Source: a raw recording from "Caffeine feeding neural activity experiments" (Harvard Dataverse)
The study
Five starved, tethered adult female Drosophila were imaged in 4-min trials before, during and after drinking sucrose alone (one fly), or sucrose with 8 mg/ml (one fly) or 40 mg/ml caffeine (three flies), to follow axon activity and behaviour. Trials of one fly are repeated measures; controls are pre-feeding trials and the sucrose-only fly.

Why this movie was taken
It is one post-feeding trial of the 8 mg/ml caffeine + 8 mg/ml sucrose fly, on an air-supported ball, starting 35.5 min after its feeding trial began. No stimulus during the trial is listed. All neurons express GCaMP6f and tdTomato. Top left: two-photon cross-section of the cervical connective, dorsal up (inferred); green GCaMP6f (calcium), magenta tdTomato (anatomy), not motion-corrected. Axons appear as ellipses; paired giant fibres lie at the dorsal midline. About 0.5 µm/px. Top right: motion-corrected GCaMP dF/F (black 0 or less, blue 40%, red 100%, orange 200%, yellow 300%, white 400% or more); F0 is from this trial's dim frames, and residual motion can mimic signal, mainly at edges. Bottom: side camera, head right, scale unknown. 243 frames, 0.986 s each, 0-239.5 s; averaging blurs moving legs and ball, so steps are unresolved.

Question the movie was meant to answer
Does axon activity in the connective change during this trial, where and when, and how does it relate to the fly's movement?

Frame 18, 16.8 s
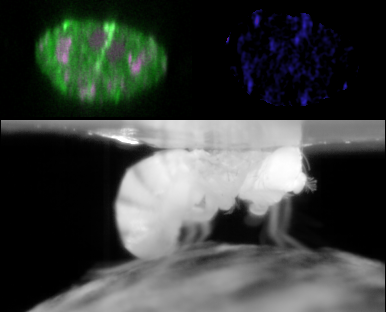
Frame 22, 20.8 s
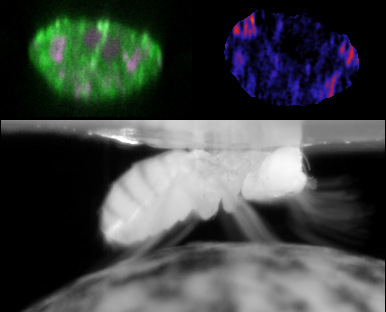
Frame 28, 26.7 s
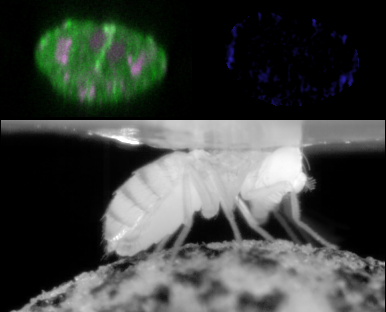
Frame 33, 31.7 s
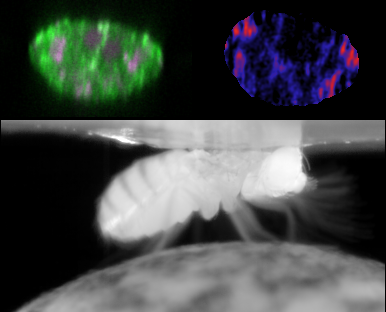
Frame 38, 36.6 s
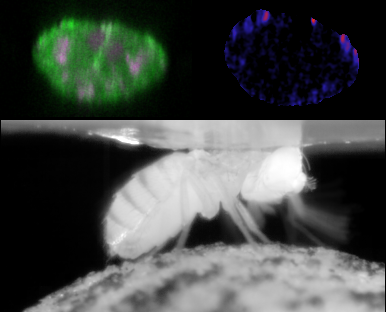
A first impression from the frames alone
Walking-related axons fall quiet during proboscis-out pushing although the ball still turns. Seen: at about 4-18, 99-104, 123-126, 133-135, 198-203 and 219-223 s the ball blurs, the hindlegs reach back, the abdomen is curled and the proboscis is out, yet walking axons are near baseline. They return as the proboscis goes in and posture changes (about 20, 204.9 and 224 s). The recurrence argues against simple adaptation within one bout. Inference: a separate motor state may turn down walking commands or leg feedback. Alternatives are that the low-friction ball partly coasts, so its motion overstates leg drive, or that other axons outside the resolved groups carry the push.

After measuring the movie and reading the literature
Walking nerve signals fade during sustained proboscis extension
In one fly, neck nerve fibres that are active during walking faded in six of seven sustained spells when the mouthpart was held out, although the ball kept moving; whether the fly was itself driving the ball then is unknown.

Whether the fly's legs drive the ball in these epochs could not be tested, and that limits everything below.

Seen: a lateral-to-ventrolateral band of axons plus a central spot brightens when this fly walks. When it curls its abdomen, reaches its hindlegs back and holds its proboscis out, that pattern drops although the ball blurs at least as much. Walking regions average 5-12% dF/F in such frames, 20-36% in walking and 2-9% at rest. Six of seven sustained proboscis-out spells on a moving ball show it; frames 192-195 do not. The difference survives blur matching, held-out pixels and bout-level testing. It is not total silence: central axons keep some signal, a dorsal-left spot is strongly active in two epochs, the first fall takes several seconds, and recovery is often partial. Low activity is also not unique: 5 of 20 walking bouts fall below 15.

The reader's 'pushing' bundles features that come apart. In frames 91-97 the fly is curled with hindlegs back and the ball turning, but the proboscis is in, and activity holds at 19-30 before falling to 3-4 at frames 101-103 with it out. Over curled moving frames the index is 8.5 out and 21.5 in. All 15 proboscis-in bouts lie above the 6 low proboscis-out bouts; 3 single-frame out bouts overlap them. Proboscis has the largest coefficient, with foreleg sweep close behind, and a foreleg-matched comparison keeps a smaller gap, 8.4 v 16.9.

Could averaging or display have made it? Averaging 16 scans cannot lower activity selectively, but it hides stepping and ball direction, so it could make dragged legs look like driving legs. Clipping below zero hides small falls. Tissue displacement is unlikely for four of five regions, where green/red differs; the dorsolateral-left region fails this check.

Inference: a feeding- or rest-like state with walking drive turned down fits best, though not far ahead of a passively turning ball or a separate leg programme using little foreleg movement. The nearest opened paper, PMC11446846, shows walking commands inhibited in feeding, but its flies halt; PMC10076225 already treats pushing and extension as distinct states. What may be new is low walking-axon activity with continuing movement. I found no such report in the passages read. It is one trial of one fly, and no other movie opened contains the state, so nothing can be said about caffeine or flies in general. Raw 80 fps video with ball velocity would decide.

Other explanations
(1) Passively turning ball with dragged or slipping legs, about 30%. For: air-supported ball, trailing hindlegs, little foreleg sweep. Against: blur does not fade over the first push (hf 2.99 then 2.71), so simple coasting is unlikely, and legs are far more blurred than at rest (sharpness 6.6, walking 7.2, still 12.6). A ball spun by its air stream is not excluded; dragged legs would blur too.
(2) A different leg programme, such as pushing or backward stepping with little foreleg use, carried by other axons, about 25%. For: foreleg coefficient 0.25; hindlegs further back when the proboscis is out; dorsal-left spot active in two epochs. Against: frames 91-97 have the same posture and hindleg reach with activity kept; the foreleg-matched difference remains. Direction could not be measured.
(3) Imaging artefact, about 5%. For: the raw section sits about 3 px differently in pushing and walking; dorsal tdTomato rises; dorsolateral-left green/red shows no difference. Against: tdTomato stays within about 5% of rest in the walking ROIs while green/red differs in four of five.
(4) Adaptation in long bouts: fits the slow fall in frames 4-13, but epochs at 101, 125 and 135 are low within 1-3 s.

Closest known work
Nearest: PMC11446846 (opened, passages; Nature 2024). GABAergic walk-OFF neurons inhibit walking commands in feeding, downstream of sugar sensing and connected to Fdg neurons known to drive halting and proboscis extension. Same: feeding-related state opposed to walking commands. Differs: those flies halt; left as new is low walking-axon activity in the neck while ball and legs move, without food.
PMC10076225 (opened, passages): classifies treadmill pushing, forward and backward walking, rest and proboscis extension, and finds ascending axons for them, including PE-ANs and MANs. Same: pushing and extension are recognised, separately encoded states. Differs: I found no fall of walking axons in extension on a moving ball; its extended data, which I could not view, may show part.
PMC9605690 (opened, passages): most recorded descending axons encode walking, few encode rest; no proboscis-dependent fall in the passages read.
PMC6197219 (opened, passages): nerve cord and connective imaging; the passages read do not report it.
PMC10168698 (not opened; abstract): compares spontaneous with forced walking; bears on the dragged-leg rival.

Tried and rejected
Curl as sufficient cause: not supported. Hindleg reach as sufficient cause: frames 91-97 speak against it. Ball blur: matched, does not explain. Drift or bleaching: time is a weak regressor and activity recovers repeatedly. Withdrawn: the still-frame contrast (proboscis out 2.3, in 13.6), because after matching foreleg movement no proboscis-in still frames remain (8-10 v 0). Ball direction: failed, so says nothing. A check was a syntax error. A recalled paper on feeding or locomotion choice was not found and is not used.

